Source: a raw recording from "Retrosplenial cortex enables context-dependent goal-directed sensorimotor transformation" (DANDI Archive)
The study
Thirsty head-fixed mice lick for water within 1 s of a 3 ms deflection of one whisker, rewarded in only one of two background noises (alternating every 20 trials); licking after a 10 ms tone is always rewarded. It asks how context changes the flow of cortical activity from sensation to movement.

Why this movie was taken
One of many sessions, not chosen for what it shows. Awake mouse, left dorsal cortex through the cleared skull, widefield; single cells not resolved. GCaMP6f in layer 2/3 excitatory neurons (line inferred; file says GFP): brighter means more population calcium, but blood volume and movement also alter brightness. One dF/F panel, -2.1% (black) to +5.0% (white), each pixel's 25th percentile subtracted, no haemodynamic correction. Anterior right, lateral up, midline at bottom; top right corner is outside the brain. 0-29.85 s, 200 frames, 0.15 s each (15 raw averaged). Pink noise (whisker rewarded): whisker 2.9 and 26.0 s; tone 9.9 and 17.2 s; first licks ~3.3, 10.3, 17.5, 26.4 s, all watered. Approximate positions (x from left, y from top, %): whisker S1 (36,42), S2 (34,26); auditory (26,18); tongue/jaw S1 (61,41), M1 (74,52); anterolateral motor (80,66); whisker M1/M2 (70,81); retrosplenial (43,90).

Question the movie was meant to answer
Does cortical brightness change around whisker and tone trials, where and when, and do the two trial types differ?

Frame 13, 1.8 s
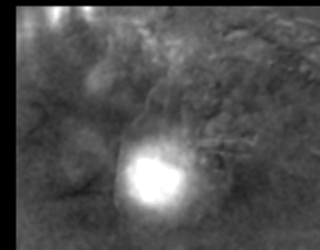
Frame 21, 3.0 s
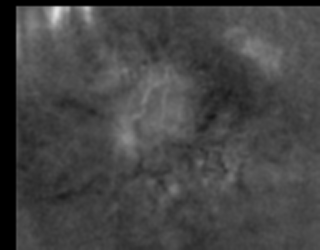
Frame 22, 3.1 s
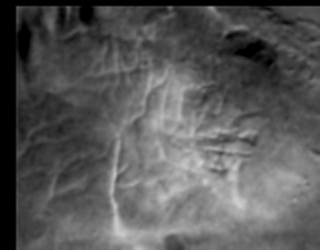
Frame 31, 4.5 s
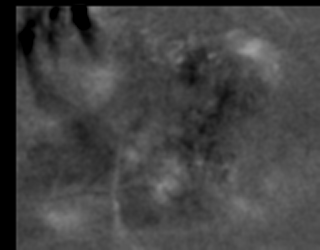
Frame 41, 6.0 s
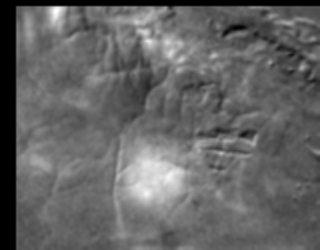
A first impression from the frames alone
A lateral focus brightens, and later darkens, together with limb S1: possible body map of S2. Seen: a patch at nearly the same lateral spot accompanies limb S1 activity at 1.8 s (weak), 4.2 and 5.1 s, 12.8 s (small, sharp) and 29.9 s (strong). At 14.4-15.3 s a separate dark spot sits close to it while limb S1 is in its undershoot, with lighter cortex between. The notes explained the focus case by case (whisking, self-made sound, reward sound, lick feedback) and did not test this pairing. Established: S2 holds its own body map and is reciprocally connected with S1. Inference: this is probably limb/trunk S2 rather than whisker S2 or auditory cortex, driven by the same body movement. Against strict coupling: the lateral patch persists at 4.5 s while limb S1 collapses, and its relative strength varies widely between bursts.

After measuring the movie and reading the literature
Second body map lights up with limb cortex
In two awake mice, a small spot at the side of the brain brightened together with the main leg-and-trunk touch area during some, not all, of that area's bursts, as would be expected of a second touch map of the body.

What could not be tested comes first: no paw stimulation, body video or blood-corrected full session was available, so the identity of the lateral focus and its cause are inference. The reported darkening at the same focus came out against the claim.

The mouse cortex holds a main touch map (S1) and a smaller lateral one (S2). The reader proposed that a lateral spot brightening with limb S1 is limb S2. A compact focus at about (29,34)% is present in frames 12-13, 86 and 199-200. Limb S1 correlates with it in no-lick frames (r=0.66 after global regression; shuffle p=0.02), including without the last frames or limb undershoots. Whisker and tongue/jaw seeds do not show it. But whisker S2 contrast tracks limb equally well (0.56), the clip's second half is weaker (0.43), and the fast component in RD052 does not peak there.

Counts: the focus accompanied 5 of 9 limb bursts here, 2 of 7 in the same mouse's other clip, 4 of 11 in RD043, 0 of 7 in RD045, and 0 of 14 in two GFP mice. So it occurs in 2 of 3 GCaMP mice and in under half of their bursts (11 of 27).

Which bursts? In RD052 it appeared in 6 of 6 bursts in which posterior limb S1 was at least about as bright as anterior, and in 1 of 10 anterior-dominated ones. The paper's forepaw coordinates lie anteriorly, so hindlimb or trunk is likely. This split was chosen after seeing the data; RD043 gives only 4 of 10, with a rank correlation of 0.63. An apparent gating by licking failed at event level in the second clip (0/2 vs 2/5) and I drop it to 8%.

Corrections: at 4.1-5.1 s the peak lies about 0.5 mm away, near whisker S2, as does the dark spot at 14.4-15.3 s. The dark phase is probably largely blood (inference).

The source paper passages use no limb seed and do not discuss limb S2. The nearest paper, PMC6972923, already mapped hindpaw and trunk in mouse S2 under anaesthesia and showed whisker S1-S2 covariation. What is left is an awake, unstimulated example in two mice. I put limb/trunk S2 at 65%. Deciding tests: hindpaw and trunk stimulation in these mice, and session-long, blood-corrected maps aligned to body video.

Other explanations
1. Whisker S2/posterior barrel activity from whisking, about 15%. For: the B position and the dark spot lie near the given wS2 point, and wS2 contrast tracks limb equally (0.56). Against for A: wS1 seed gives r=-0.48; A did not rise at the cleanest whisker frame (3.0 s, -0.77), though limb S1 was then collapsing.
2. Auditory response to self-made sound, about 6%. Against: auditory-point contrast vs limb 0.00 (-0.35 quiet). Tone maps were too mixed with licking to settle it.
3. Blood, movement or processing, about 8% for bright A; about 70% for the dark phase (judgement). Against for bright: 0 of 14 GFP bursts, no GFP lateral peak. For: uncorrected data; fast component weak in RD052; vessel edges give contrast r up to 0.83 in GFP.
4. Chance coactivity, about 6%. Against: shuffle tests, second mouse.

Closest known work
NEAREST: PMC6972923 (opened): voltage-dye imaging in anaesthetised mice; trunk, tail, forepaw and hindpaw touch mapped in S2 of one animal, mirrored map lateral to S1, whisker S1/S2 amplitudes covarying by trial. Differs: anaesthetised, evoked, covariation for whiskers only. Left as new: an awake, unstimulated example in 2 mice, with area identity inferred. It cites Carvell & Simons 1986/1987 (not opened).
PMC5328594 (opened by keyword): widefield GCaMP seed maps including hindlimb S1, awake and anaesthetised, S2 in its area list; I saw no stated hindlimb S1-S2 pair.
PMC6814845 (opened by keyword): anaesthetised voltage imaging, hindlimb S1 seed maps, secondary hindlimb regions in view.
PMC8795561 (opened by keyword): forelimb S1-S2 mouse fMRI, S2 driven mostly by S1; anaesthetised.
PMC7026117 (opened by keyword): spontaneous limb S1 motifs.

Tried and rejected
Licking as the gate: frame averages supported it, event counts did not. Raw seed correlation: dominated by global signal. Best-pixel contrast search: also high in GFP mice (0.76, 0.83). Whisker/tone maps: mixed with licking. Same-spot darkening: rejected. Last-frame effect: removed, result unchanged. Misalignment of the RD052 clips: 2 px. PROCESSING: dF/F, 25th-percentile subtraction and 0.15 s averaging cannot by themselves make a compact bright spot present in single frames. Global regression can create negative surrounds and sharpen peaks, so those are not evidence alone; 0.15 s averaging hides any S1-S2 delay; display clipping saturates limb S1 at frame 13; the 30 s excerpt limits event counts; missing motion and blood correction can shape the strip and the dark phase.

